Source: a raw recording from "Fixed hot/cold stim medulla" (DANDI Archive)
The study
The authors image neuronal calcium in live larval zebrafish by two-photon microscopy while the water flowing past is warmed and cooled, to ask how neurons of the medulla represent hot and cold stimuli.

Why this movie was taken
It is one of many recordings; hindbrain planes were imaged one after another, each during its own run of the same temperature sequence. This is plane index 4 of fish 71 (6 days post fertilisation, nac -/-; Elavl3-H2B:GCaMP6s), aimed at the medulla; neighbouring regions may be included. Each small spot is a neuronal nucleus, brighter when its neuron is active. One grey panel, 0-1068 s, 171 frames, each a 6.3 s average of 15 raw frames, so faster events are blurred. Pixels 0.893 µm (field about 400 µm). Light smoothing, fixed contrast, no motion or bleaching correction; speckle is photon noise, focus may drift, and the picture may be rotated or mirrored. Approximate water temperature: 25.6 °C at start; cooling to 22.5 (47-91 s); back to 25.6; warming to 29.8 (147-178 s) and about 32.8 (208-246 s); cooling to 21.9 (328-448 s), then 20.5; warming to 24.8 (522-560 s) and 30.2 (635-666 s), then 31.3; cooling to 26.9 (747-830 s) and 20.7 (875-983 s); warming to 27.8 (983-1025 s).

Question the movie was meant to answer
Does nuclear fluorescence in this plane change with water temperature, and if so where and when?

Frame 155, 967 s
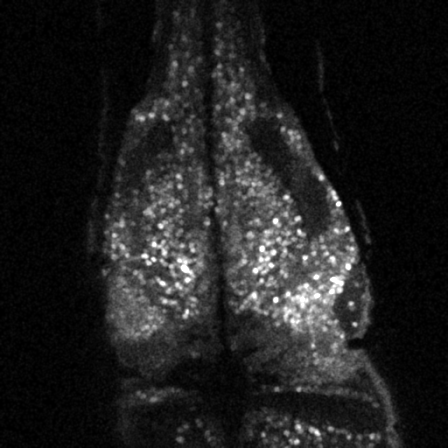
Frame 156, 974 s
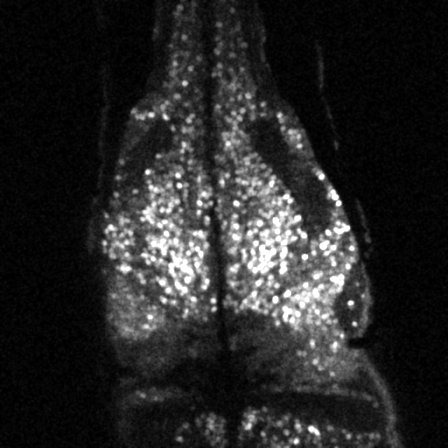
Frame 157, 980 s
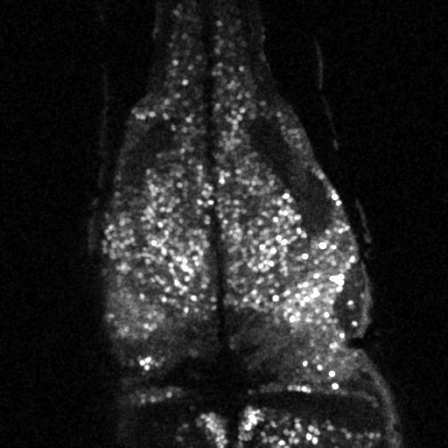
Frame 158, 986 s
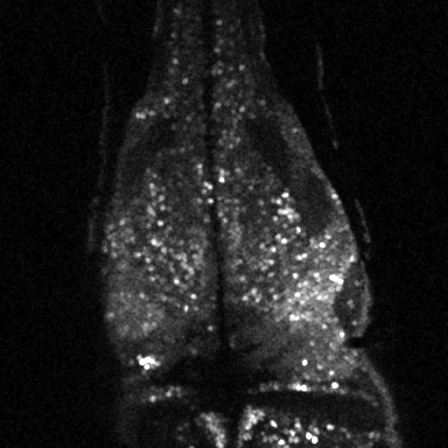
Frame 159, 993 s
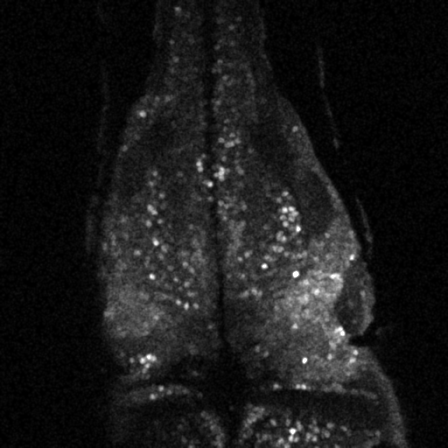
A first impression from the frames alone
A non-thermal burst ignites the medulla and reaches the midbrain about one frame later. Seen: medullary neurons fill in at 967 s, peak at 974 s and are largely back by 986 s. The medial tectal pair has only begun at 974 s, peaks at 980 s and lingers. The spinal end does not surge, and the probable cerebellum changes little. Water was cooling smoothly, so temperature level or rate cannot readily set this timing. Inference: a struggle or arousal command with delayed midbrain input. A stranger option is a seizure-like or slowly spreading event: the two sites are roughly 150 µm apart and peak about 6 s apart. However, intermediate tissue does not light in order and recovery is quick, so true spreading depolarization looks unlikely.

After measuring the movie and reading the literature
Hindbrain burst followed seconds later by midbrain cells
Once in this recording of a larval zebrafish in changing water temperature, most hindbrain neurons in view flared together for about 20 seconds and a pair of midbrain cell groups followed about 7 seconds later; a similar hindbrain burst with a few late forward cells was seen once in another plane of the same fish, and its cause is untested.

What could not be tested comes first. There is no tail or nerve recording and no raw 0.42 s frames, so neither the cause of the burst nor the true sub-frame delay is known.

What is seen. Between 967 and 986 s the rostral medulla on both sides rises to about three times its usual brightness, and 207 of 289 responding nuclei peak in one 6.3 s frame. It is the largest event of the movie. Paired cells at the medial tectal edge, probably torus longitudinalis (TL), follow: 11 of 18 spots peak one frame later, 5 later still, 2 not later. The centroid lag is 7.1 s (5.9-9.0 across spots). A left cluster in the probable cerebellum is later, 5 of 6 spots dark at the medullary peak, but its lag is loose (6.3-15.4 s).

Could processing have made it? Averaging 15 frames blurs timing to 6.3 s and hides brief bouts; it cannot move a peak by a whole frame. Saturation clips about 1% of pixels at the peak. TL is dark in all 19 other frames with the same in-plane shift. Depth was not measured, and a single plane cannot show where the activity began.

Two corrections to the first reader: the spinal end does surge, chiefly at 955 s in a movement-blurred frame, and the probable cerebellum does respond.

Against my reading. TL onset overlaps the medullary peak: only 4 of 18 spots are dark in that frame. TL follows none of 12 other surges in the movie, so it is not a routine movement echo. TL and the cerebellar cluster also rise in cold water earlier. In the other plane of this fish a burst at 553 s is followed by a rostral row (6 of 6 spots peak later, 4 of 6 dark at the burst), but similar late counts occur there without a burst. That burst also lies within one frame of a smaller surge in this movie at the same warming step, so a temperature trigger is not excluded. No other fish repeats it (0 of 3 movies).

I favour a strong motor or arousal episode, about 60%. The nearest work, PMC10667368, shows TL firing within a few hundred milliseconds of swims. What is left as new is a seconds-long lag, seen once. A threshold effect or a second movement could explain it. A seizure-like wave (PMC9139036) is unlikely: no gradient in the medulla, cerebellum after TL, quick recovery.

Shown: burst, order, one partial repeat. Inferred: motor origin, TL and cerebellar identity.

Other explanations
1. Temperature trigger or gate (about 20%). Both bursts lie near a ramp and one matches a smaller surge at the same stimulus phase (above). Against: the two large bursts fall in opposite phases and neither repeats at full size.

2. Threshold or slow indicator rather than neural delay (about 20% for TL). TL is +9% at 155 and overlaps the medullary peak; a threshold crossed only by peak drive could shorten the real lag. Harder for the cerebellar cluster (5 of 6 dark at 156) and the plane-0 row (4 of 6 dark at 89).

3. A separate later event, such as a second or eye movement (about 20%). Not testable here.

4. Seizure-like caudo-rostral wave (about 5%). Spinal, medulla, TL order resembles it (PMC9139036). Against: 18 s gap, no medullary gradient, cerebellum after the more rostral TL, recovery in about 20 s.

5. Spreading depolarisation (under 2%). Same objections. Fish 76 shows a field-wide sustained state for comparison.

6. Motion or depth artefact (under 3%). Matched-shift frames show TL dark, 0 of 19; true depth was not measured.

Rivals overlap, so figures do not sum to 100.

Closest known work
NEAREST: PMC10667368 (opened). Spontaneous fictive swims are followed by calcium transients in 214 of 352 TL neurons, within a few hundred ms. Same: TL active after a motor-type event. Left as new: a lag near 7 s behind a medulla-wide burst, no response to smaller surges, and a later cerebellar-edge cluster; here one event, no motor recording.

PMC12265949 (passages opened): noradrenergic drive gives fast excitation then delayed inhibition of hindbrain motor circuits, with struggle-like swims. Differs: futility assay; TL not in the passages returned.

PMC9139036 (passages opened): drug-induced seizures with a caudo-rostral ictal wave. Differs: convulsant, brain-wide.

PMC6134141 (passages opened): locomotion-related hindbrain cells; struggles excluded.

PMC8788132 (passages opened): TL input to tectum, visual.

PMC7082427, PMC7886788 (abstract openings only): TL anatomy and connections.

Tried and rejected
- In-plane drift as the source of TL: rejected, 0 of 19 matched-shift frames bright.
- A wave within the medulla: no gradient in main (rho 0.01); plane 0 weak and not significant (rho 0.16, p=0.07).
- Field-wide counts of late-onset nuclei: not specific, 9-64 after ordinary surges and 47 for the burst.
- Rostral-only late counts: frame 156 ranks first of 153 in main, but in plane 0 frame 143 scores above the burst, so this is weak support there.
- My earlier statement that the bursts do not recur at matching stimulus phases is withdrawn: main frame 88 is a smaller surge at the plane-0 burst's phase.
- 'Late' frames in rec_16127228 and rec_16127260 with up to 80 rostral spots coincide with no sampled burst peak, so late rostral rises also occur without bursts.
- Raw 0.42 s frames: not available.

